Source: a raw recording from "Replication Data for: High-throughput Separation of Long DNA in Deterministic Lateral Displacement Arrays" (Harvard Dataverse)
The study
The authors push purified, stained DNA by pressure through PDMS deterministic lateral displacement arrays, in which objects above a critical size are expected to be shifted sideways by the pillars while smaller ones follow the flow. They vary DNA length, concentration, flow speed and array design. There are no cells; transport is passive.

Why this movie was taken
It is one of a pressure series with phage T4 DNA (166 kbp, 2.3 µg/mL, 0.9x TE plus Pluronic) comparing two devices of similar nominal critical diameter but different row shift (1/50 here, 1/20 in device #2). The low concentration was chosen to limit concentration effects. Grey is widefield fluorescence of YOYO-stained DNA; pillars are unstained (pitch about 18 µm, gaps 2.8 µm). The view is the array outlet, 10x, 1.6 µm/pixel, flow inferred bottom to top, about 4.1 mm/s in the gaps. Sample enters along one side beside DNA-free buffer; which side in this view is not stated. The 220 consecutive frames, 51.7 ms apart (50 ms exposure), are from the middle of a 120 s recording; flow start is unknown. Moving DNA is motion-blurred, and apparent pattern motion may be aliased.

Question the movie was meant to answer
How is the DNA distributed across the array width at the outlet at this flow speed in this device?

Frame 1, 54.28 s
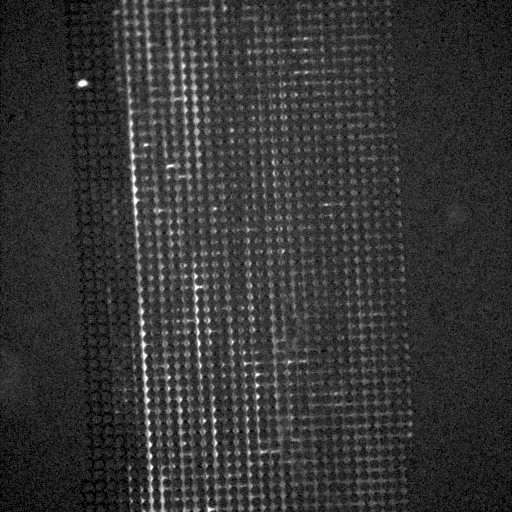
The system is a dilute solution of long phage T4 DNA, pushed by pressure past pillars. At rest each molecule is a micrometre-scale coil, comparable to the 2.8 µm gaps and probably well above the critical diameter of about 0.6 µm that an empirical rule gives for this gap and row shift, although 1/50 lies outside the range fitted [PMC5827740]. Around pillars at millimetres per second it is probably stretched and recoiled faster than it can relax, so its effective size is not fixed. Molecules that behave as large should be bumped along the slightly tilted pillar columns, while those that behave as small should follow the flow. The experiment asks where this leaves the DNA across the outlet.

DNA now fills most of the width unevenly. It is concentrated in a few lanes on the left, the strongest forming a sharp boundary with a nearly DNA-free strip by the left wall, and it thins to a weaker signal reaching the right edge. Lanes running along columns fit bumping, but the sample's entry side is unknown, so one frame cannot establish displacement. Short bright segments also cross between columns, suggesting sideways exchange or DNA stretched or caught across gaps.

At the listed gap speed DNA would travel up to about 200 µm, some eleven pillars, per exposure, so continuous lanes are travel streaks of DNA, not single molecules at rest.

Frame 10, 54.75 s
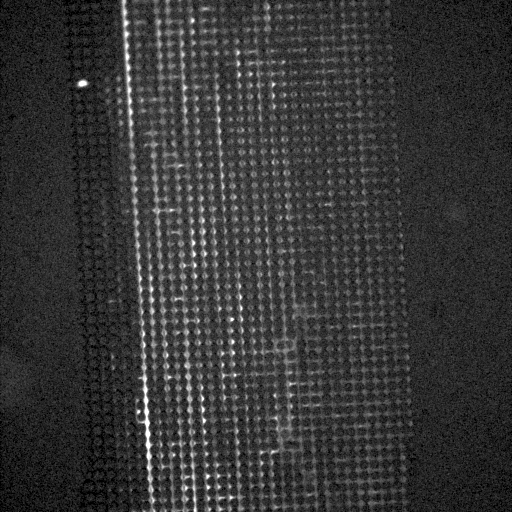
The DNA is being replaced continuously while its broad distribution across the outlet holds. The stream's edge stays on the same column, with only faint DNA in the strip beyond it and a dim signal reaching the right side. Along that edge, bright stretches come and go within about 0.1 s, and other bright lanes shift among the left-hand columns, so molecules probably arrive in uneven groups. A steady edge along one column fits bumping toward the left wall, but an undisplaced sample stream could also give an edge.

Some sideways links recur or persist, including a faint outline around a pillar right of centre. There DNA is probably snagged, or a local fault in the array diverts it. A small loop also appears around a pillar just outside the edge lane late in the interval, suggesting occasional escape.

The earlier eleven-pillar estimate is an upper limit, because flow slows in the wider spaces between gaps.

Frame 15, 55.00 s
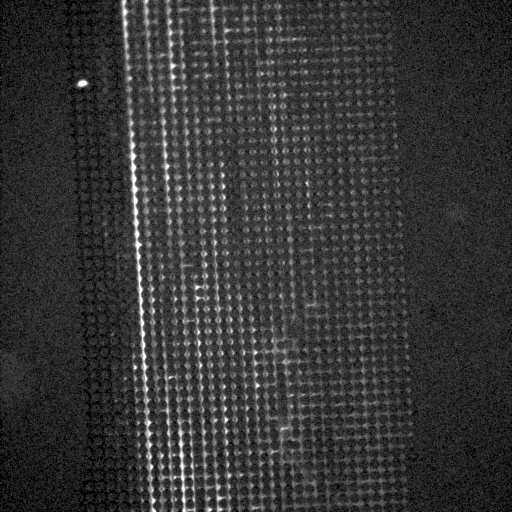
A compact packet of DNA rides one column through this interval, the clearest sign so far of column-following. It leaves a bright streak about eight columns inside the edge lane and reaches the downstream end of the view without changing column over some 30 pillars. Successive streaks are about 140 µm long and meet nearly end to end, advancing about 155 µm per frame, so it travels at roughly 3 mm/s with the inferred flow and aliasing is unlikely here. That is eight or nine pillars per exposure, less than the gap speed alone would give, as expected if DNA slows between gaps. The packet may be one bright molecule or several entangled ones.

The edge lane holds its column. The left array boundary runs parallel to the columns for most of the view but steps by one column near the upstream end, as a 1/50 row shift requires, so the lane lies six columns from the boundary before the step and five after it. DNA staying on its column through this favours bumping over an undisplaced stream.

The outline around the right-of-centre pillar fades while nearby sideways links recur, favouring a local array fault over permanently snagged DNA.

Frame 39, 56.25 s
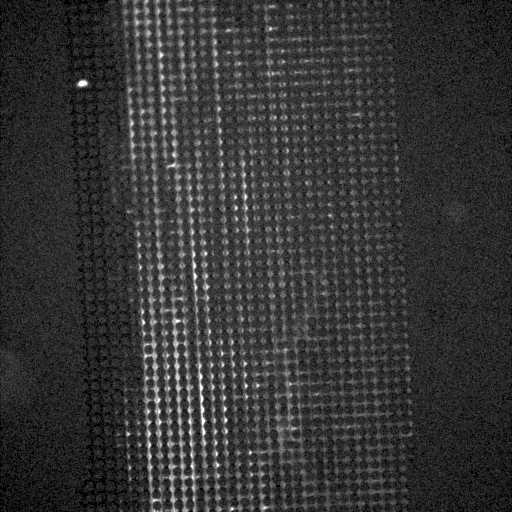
The DNA stops concentrating in one dominant edge lane and spreads over about eight columns, while the stream's outer boundary stays put. The edge lane has been strong for just over a second, until about 55.6 s, then weakens unevenly, with a brief partial recovery near 56.0 s. By 56.25 s it is patchy, and the neighbouring columns and a lane several columns inside are as bright or brighter. At about 3 mm/s DNA crosses the view in just under 0.3 s, so a bright period of about four crossings and a decline lasting several more probably reflect what arrives from upstream. Long-lived clumps or an uneven supply could both do this. The fixed boundary still fits bumping, but the lane's brightness measures momentary supply as well as sorting.

Some sideways exchange is local. DNA repeatedly hooks between columns at one site a few columns inside the edge, already lit at 54.28 s and lit often again from about 55.5 s, probably at a damaged or fouled pillar. DNA also outlines a few edge pillars late on, and a faint lane runs outside the boundary near the upstream end, so confinement is leaky.

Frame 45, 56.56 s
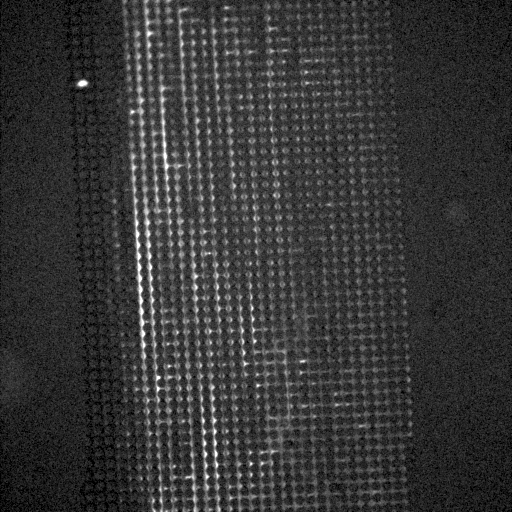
The DNA is concentrating again in the outermost columns of the stream, while the stream's outer boundary stays put. First a group spread over about six to eight columns moves downstream and refills the dim downstream part of the edge. Then a brighter pulse rides the two outermost columns, entering at the upstream end by 56.45 s and reaching mid-view by 56.56 s, at roughly 2.5 mm/s in the inner of the two. Because these pulses travel with the flow, the edge's recovery supports uneven supply from upstream rather than a change in sorting here.

DNA still changes columns at fixed places. Sideways links recur at two sites about four rows apart a few columns inside the edge, and by 56.56 s a bright streak begins at one of them. Repeated crossings by freshly arriving DNA suggest damaged or fouled pillars steering it, though briefly snagged molecules could contribute. The right-of-centre path also remains visible, so its earlier fading was temporary. A faint lane outside the edge shows that some DNA still leaks past the boundary.

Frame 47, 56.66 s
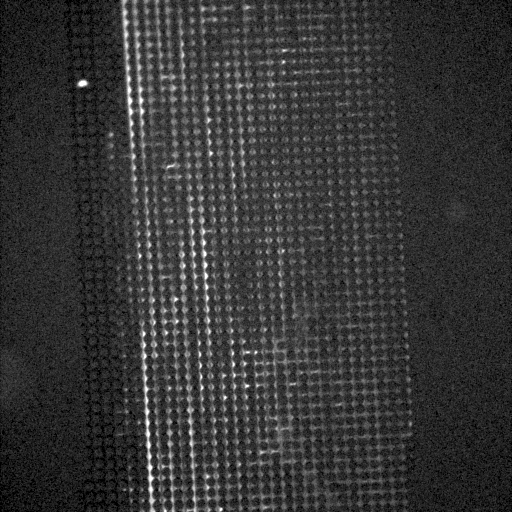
The DNA keeps arriving in separate pulses that follow the pillar columns, so the outer lane's brightness tracks supply. The pulse in the two outermost columns moves downstream and leaves a dimmer stretch of the same columns behind it. A second pulse, mostly in the outermost column, enters at 56.61 s and fills the upstream third by 56.66 s. The pulses advance about 130–180 µm per frame, roughly 2.5–3.5 mm/s; the ragged front and tail make this approximate.

About five to six columns further in, two bright neighbouring lanes also travel downstream side by side without converging on the edge. DNA can therefore follow the tilted columns from wherever it enters them. Bumping at 1/50 shifts it only about one column across this view, so its position mostly reflects sorting and supply upstream.

At the downstream crossing site inside the edge, the streak seen earlier moves on, yet a short bright sideways segment remains. Brief snagging there now looks more plausible, probably alongside a local flow fault.

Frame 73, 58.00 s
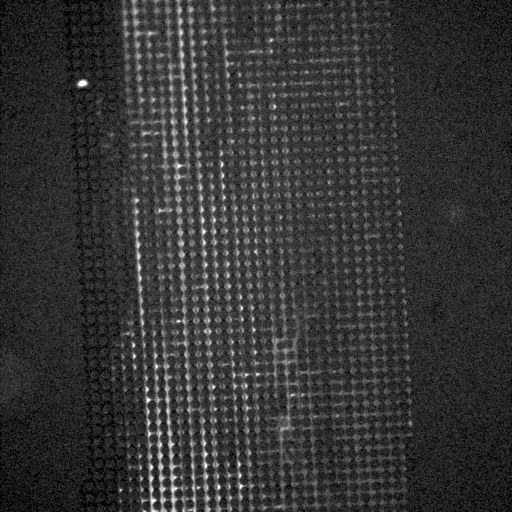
The DNA's outer boundary holds its column on average while its contents turn over about once every 0.3 s, so the boundary is a lasting feature of where DNA has been delivered and the brightness within it follows supply. The outermost lane carries DNA along the whole view at 56.87 s, is broken by dim stretches at 57.13 and 57.33 s, and is strong again downstream at 57.80 s. At 58.00 s only a streak ending sharply at mid-view remains on that column downstream, while inner columns carry as much DNA there and a multi-column group fills the upstream end. Inner DNA therefore reaches the outlet without joining the edge.

The boundary also widens briefly. At about 57.45–57.7 s a pulse runs downstream along the column just outside the edge, locally more than half as bright as the edge lane, so DNA can be carried along that column too.

The two crossing sites inside the edge relight on the same rows for over a second, several DNA turnovers, shifting the balance back toward fixed faults, with transient snagging there possible. The right-of-centre path, now a clear stepped route between columns, fits this too. Faint upstream lanes outside the boundary show that leakage continues.

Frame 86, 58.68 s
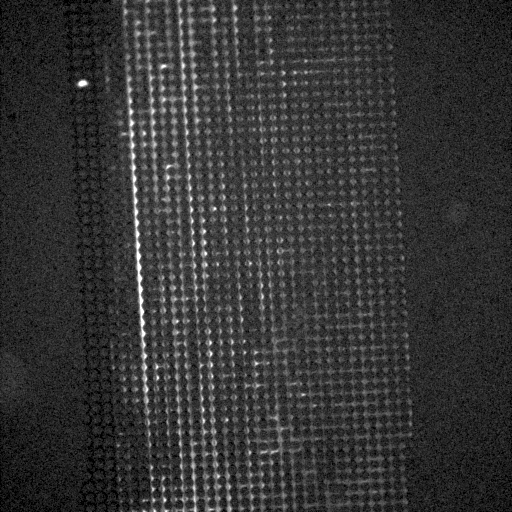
The outermost lane is recovering because a long train of DNA is passing along it. The lane is patchy at first, reconnects by about 58.21 s and brightens most in its upstream half at 58.57 s. By 58.68 s that bright section spans much of the view, with a dimmer stretch behind it. It covers roughly 350–450 µm, well beyond the 150 µm or so that DNA moves in one exposure, so it probably contains many closely spaced molecules or a strung-out clump. Another lane about five columns inward brightens and fades separately, so the columns receive DNA unevenly.

A faint packet also travels about two columns outside the edge. It enters upstream near 58.32 s and moves along its own column at about 2.6 mm/s until 58.47 s, then slows to roughly 0.5–1 mm/s in the downstream third before moving on. DNA can thus ride columns beyond the edge, sometimes dragging or being held there. The edge may simply be the outermost well-supplied column, and bumping predicts column-following without capping sideways movement here.

The right-of-centre path keeps relighting with changing links, still consistent with a local fault plus brief snagging.

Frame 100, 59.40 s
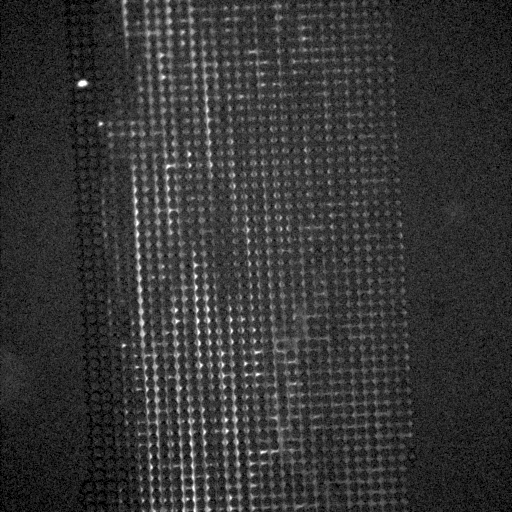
The outer DNA lane runs through its supply train by train, and by the end DNA reaches sideways beyond its usual edge. The long train in the outermost lane moves on at about 3 mm/s and exits downstream. A group spanning five to eight columns passes around 58.94–59.04 s, the edge lane reconnects by 59.14 s, and a streak about five columns inward stands out at 59.30 s. By 59.40 s the edge lane stops abruptly in the downstream third, with a broad group arriving upstream.

In that gap, two neighbouring rows carry DNA across several columns, ending about three columns outside the edge in a compact spot. The spot forms from leaked DNA that comes from upstream: a faint packet follows the column three outside the edge at about 1.5 mm/s from near 59.14 s, then nearly stops at 59.35–59.40 s and brightens as it loses its motion blur. The DNA is therefore briefly held there rather than newly thrown outward from the edge. A similar spot appeared at 59.04 s, two rows away, so this stretch of the outer strip may hold DNA repeatedly. What feeds the two sideways rows is less clear.

The downstream inner crossing site relights on its old row, supporting a fixed fault there.

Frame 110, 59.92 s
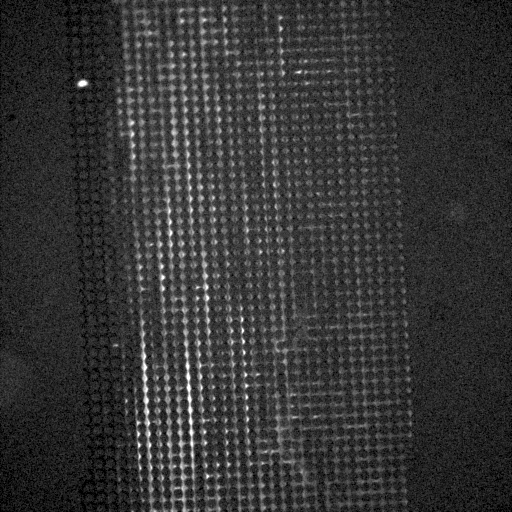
The DNA passes as another broad group followed by narrower trains, while the main edge keeps its column. The group that was upstream at 59.40 s fills mid-view by 59.51 s and is at the downstream end by 59.66 s, keeping its width of roughly six columns. Thinner supply follows. Then the outermost lane strengthens around 59.76 s, and by 59.92 s it and a lane about four columns inward are the brightest upstream, while DNA downstream is spread fairly evenly over many columns.

The outward excursion at 59.40 s was brief. Its spot stays on the same row at 59.45 s, and the DNA then lets go: the faint packet runs on along its column at about 1.4 mm/s and leaves downstream by 59.61 s, with a weak remnant outlining a pillar near the old rows. This DNA was probably snagged or slowed for about 0.1 s and then released.

Sideways links relight along the right-of-centre path. Another possible fault or snag appears farther downstream on that side, where a streak and short crossings persist over the last 0.1 s.

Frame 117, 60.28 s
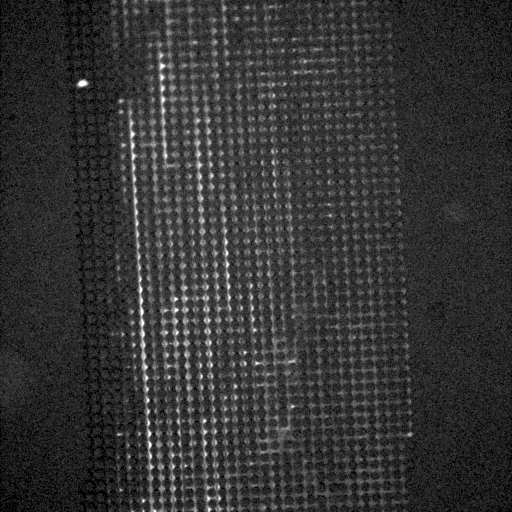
The DNA passes as two trains in the outermost lane, with a supply gap between them, while the lane keeps its column. The first train spreads downstream until 60.18 s. A gap several columns wide then moves downstream, and by 60.28 s it lies near the downstream end, followed by a second long train with a sharp front. A lane about four columns inward advances at roughly 3 mm/s over 59.92–60.07 s without joining the edge, so DNA still travels along whichever column it occupies.

The two inner crossing sites light again on their old rows as one packet passes. A bright streak about three columns inward starts at the upstream site at 60.23 s and at the downstream site, with a sideways hook, at 60.28 s. It is the same packet, already visible upstream of both sites at 60.12 s and moving along its column at about 2 mm/s. Its tail lines up with each site in turn. Moving more slowly than its neighbours, it may be dragging on pillars or briefly held there, with a little DNA diverted sideways.

Faint leakage outside the edge continues. A spot on the right boundary stays on one row for about 0.2 s, probably snagged DNA.

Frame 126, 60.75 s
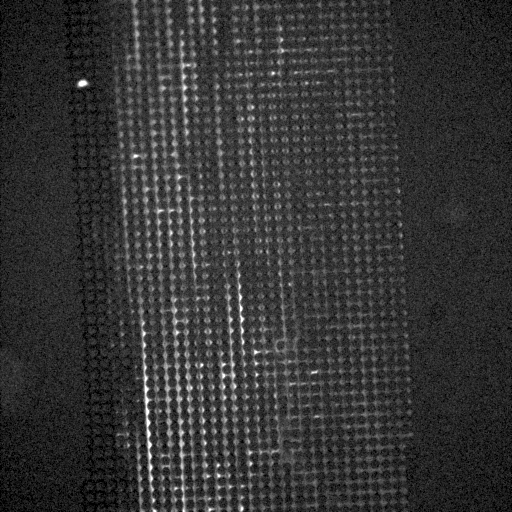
The outermost DNA lane runs nearly empty for a moment and then refills, while keeping its column. The long train leaves downstream, its tail advancing at roughly 3 mm/s between 60.38 and 60.49 s. The lane is at its weakest so far around 60.54–60.64 s, less bright than several inner columns. The inner columns stay supplied meanwhile, so this is a gap in one lane rather than in the whole stream. A new train then enters the edge lane and fills its upstream part by 60.75 s.

The fringe also changes: DNA occupies the column just outside the main edge, first upstream around 60.49 s and, by 60.75 s, as a fairly continuous lane through much of the downstream half. This supports reading the edge as the outermost well-supplied column rather than a barrier.

About nine columns inward, a bright streak advances along its own column over the last frame without joining the edge, though more slowly, nearer 2 mm/s. Uneven blurring or brief holding could explain that. The right-of-centre path relights, again looping around a pillar, which favours a persistent local fault.

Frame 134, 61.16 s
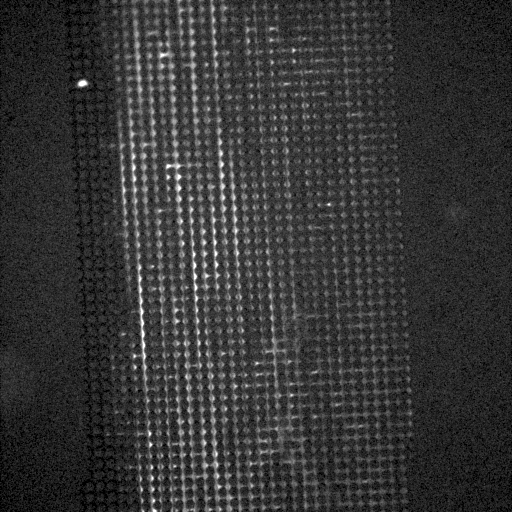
The DNA now arrives as one train and then as a wider group, which temporarily widens the stream outward by one column. The train seen at 60.75 s runs along the main edge lane and has mostly left downstream by 61.01 s. After a supply gap, brighter DNA follows in many of the outer ten columns. It includes the column just outside the main edge, which brightens upstream at 60.95 s, locally matches the edge lane near mid-view at 61.05 s, and carries its bright section farther downstream by 61.16 s, where it is about half to two-thirds as bright as the edge lane. This extra lane travels with the flow, so it probably entered upstream rather than leaking across here. It repeats, more strongly, the pulse in this column near 57.5 s. The main edge remains the brighter of the two overall.

The inner streak at 60.80 s had advanced at about 3 mm/s, so its earlier slowness was probably brief.

DNA hooks sideways at the downstream inner site from 60.95 to 61.16 s, on the same row while its surroundings turn over, fitting a fixed fault with possible snagging. The right side stays dimmer than the left.

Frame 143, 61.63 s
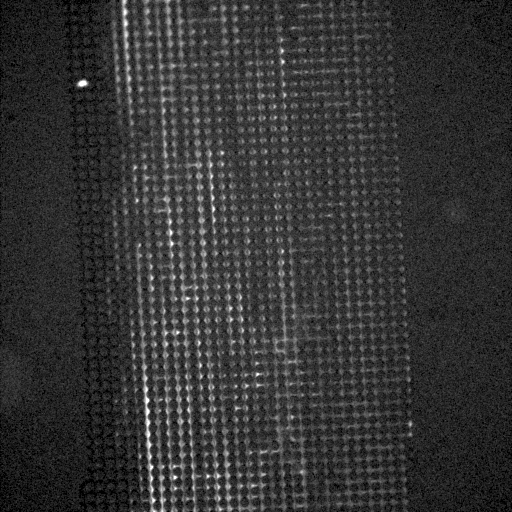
The brighter DNA moves on, and the stream narrows back toward its usual edge. The bright section in the column just outside leaves downstream by about 61.26 s, so the outward widening lasted only as long as its supply, though some DNA stays in that column. After a gap and further patches in several columns around 61.32–61.42 s, a compact train enters the main edge lane. Its tail retreats downstream at about 3 mm/s between 61.47 and 61.63 s without changing column. By 61.63 s it is at the outlet end with dimmer DNA beside it in the outer column, while a second train fills the lane upstream and the gap between them is sparsely supplied.

The upstream inner crossing site stays lit through several turnovers. At 61.63 s a streak lies mainly upstream of its sideways hook and fades there, as the streak at the downstream site did at 61.16 s. Arriving DNA is probably turned aside or briefly held at these places. A spot recurs on the right boundary, probably another snagging point.

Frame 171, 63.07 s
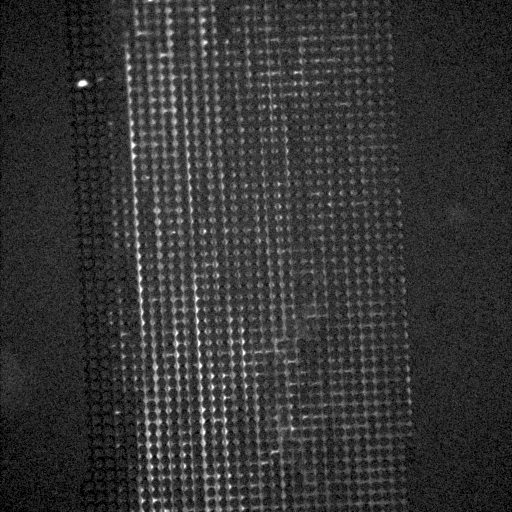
The DNA keeps the same broad distribution through several more replacements: richest from the main edge to about eight columns inward, with a fainter tail reaching the right side. What varies is how each supply fills those columns. The two outermost bright columns strengthen as DNA enters upstream near 62.2 s, carry nearly continuous lanes at 62.35 s and stay strong downstream until about 62.5 s. At about 3 mm/s this supply is longer than the view. By 62.61 s the edge has weakened and its inner neighbour is as bright or brighter. By 62.82 s the edge lane is broken and inner columns are brighter, and by 63.07 s a new train fills most of the edge lane but ends sharply near its downstream end.

At 63.07 s another streak, about five columns inward, begins abruptly near mid-view, and scattered faint DNA persists outside the edge. Inner DNA therefore still coexists with the edge lane at the outlet, suggesting incomplete bumping or a wide entry stream.

The right-of-centre loop is visible throughout, with brighter spots and links nearby at times. A fixed fault that repeatedly diverts and sometimes briefly holds DNA explains this better than one permanently snagged molecule.

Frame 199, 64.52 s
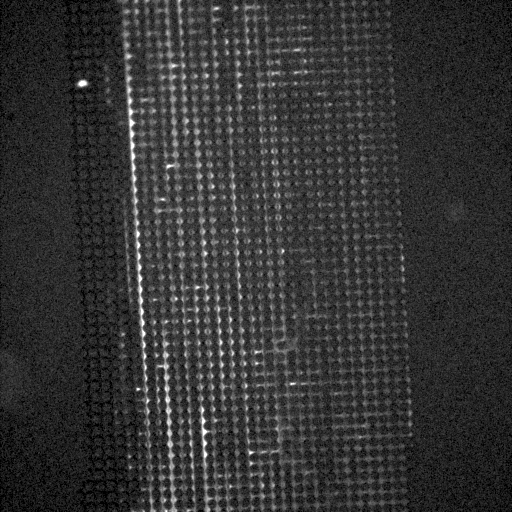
The outermost DNA lane gives way to its inner neighbour for about half a second, then carries its longest supply since the strong period near 55 s. From about 63.17 to 63.7 s the brightest outer lane is one column inside the main edge; at 63.33 s the edge's own column is dim downstream. By 63.80 s DNA still favours that inner column downstream but the main edge column upstream, and by 64.06 s the main edge carries DNA along most of the view. Successive supplies probably entered different columns, although a crossing near mid-view at 63.80 s is possible. Either way, the dominant lane wanders by a column.

The edge lane then stays strong, with one short dip, for more than two crossings of the view, so at about 3 mm/s its supply stretches over a couple of millimetres, too far for a single clump. By 64.52 s its bright section spans roughly 500 µm, while upstream DNA is brighter about two and five columns inward, so the next supply is again mixed.

DNA hooks sideways at the downstream inner site at 63.80, 64.26 and 64.52 s, on one row throughout, and the upstream site is also lit at the end. A right-of-centre crossing near the upstream end appears at 64.26 and 64.52 s. Both fit fixed faults, with brief snagging possible.

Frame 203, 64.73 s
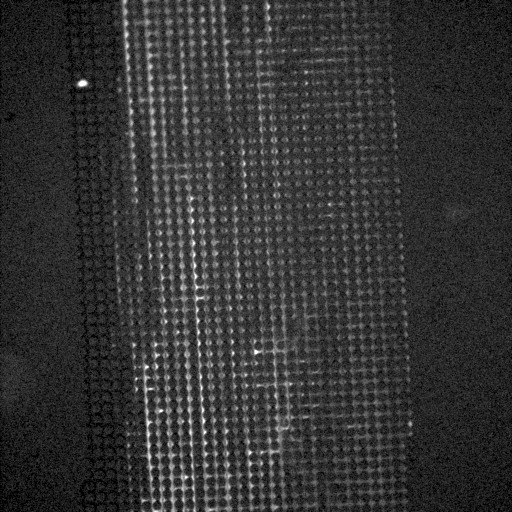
The outermost lane runs out of supply and a mixed group replaces it. The edge train's tail retreats toward the outlet at about 3 mm/s from 64.63 to 64.73 s, leaving a gap several columns wide that also moves downstream. Behind it, a group arrives spread from the main edge across about eight columns, with the edge lane refilled upstream on its old column. Faint DNA about two columns outside runs past the gap, so leakage does not depend on a full edge lane.

About five columns inward, DNA keeps hooking sideways on the same mid-view rows while its lane turns over. This adds another probable fixed fault, and may explain the streak that began abruptly nearby at 63.07 s.

One column inside the edge, a short streak advances only about 1 mm/s, its successive segments nearly meeting. This is probably one clump or molecule dragging along pillars or repeatedly held, so DNA transport is not uniformly fast even within neighbouring columns.

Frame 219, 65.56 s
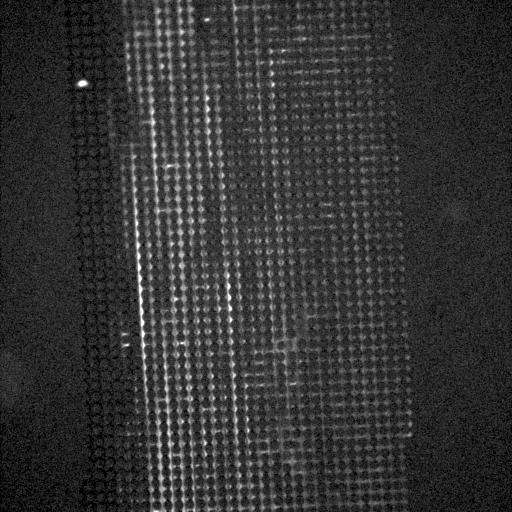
The DNA supply runs from mixed to concentrated over this interval, while the main edge lane keeps its usual column. The mixed group first breaks into scattered short bright segments at 64.99 s, and by 65.14 s lanes about three to four columns inward outshine the edge. A train then enters the edge lane, travels from the upstream half at 65.30 s to beyond mid-view by 65.40 s at roughly 3 mm/s, and is replaced by another about 250–350 µm long by 65.56 s. Behind that one, the next two columns inward are brighter, so the supply is again shifting inward. A separate streak about eight columns inward at 65.56 s shows that DNA still reaches the outlet without joining the edge.

Two compact spots appear on neighbouring rows nearly two columns outside the edge at 65.56 s, one of them already lit on its row at 65.50 s. They are stretched sideways in the slow spaces between successive pillars, so they are probably leaked DNA briefly held or slowed there.

The right-of-centre loop and a link near its upstream end recur on fixed rows through several turnovers, fitting local faults with occasional snagging.

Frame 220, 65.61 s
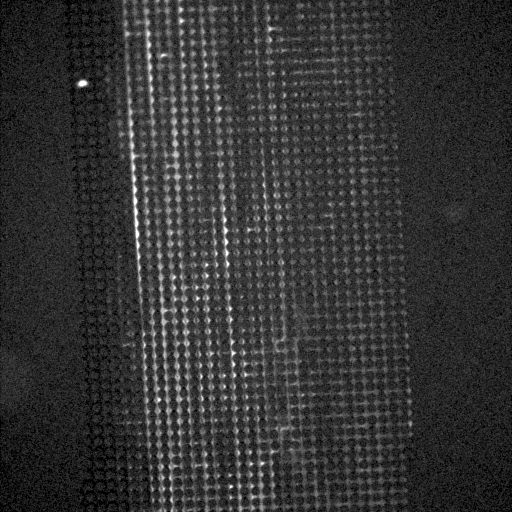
The DNA train in the outermost lane travels downstream on its usual column, and a broader, mixed supply follows. The train's bright section advances about 150 µm in one frame, roughly 3 mm/s, so its arrival nearer the outlet end is transport along the column, with no visible change in sorting. At the upstream end, DNA now spreads more evenly over about ten columns, which makes the supply more mixed again.

The streak about eight columns inward also keeps its column but advances only about 100 µm, near 2 mm/s. Its length is about the same and its successive positions nearly meet, so this DNA is probably truly slower, perhaps dragging on pillars.

Outside the edge, the two compact spots fade to traces on the same rows, fitting leaked DNA briefly held and then mostly released. Of the two inner crossing sites, the downstream one is lit in the same place again while the upstream one goes dark, so a fixed fault there still depends on passing DNA to show.

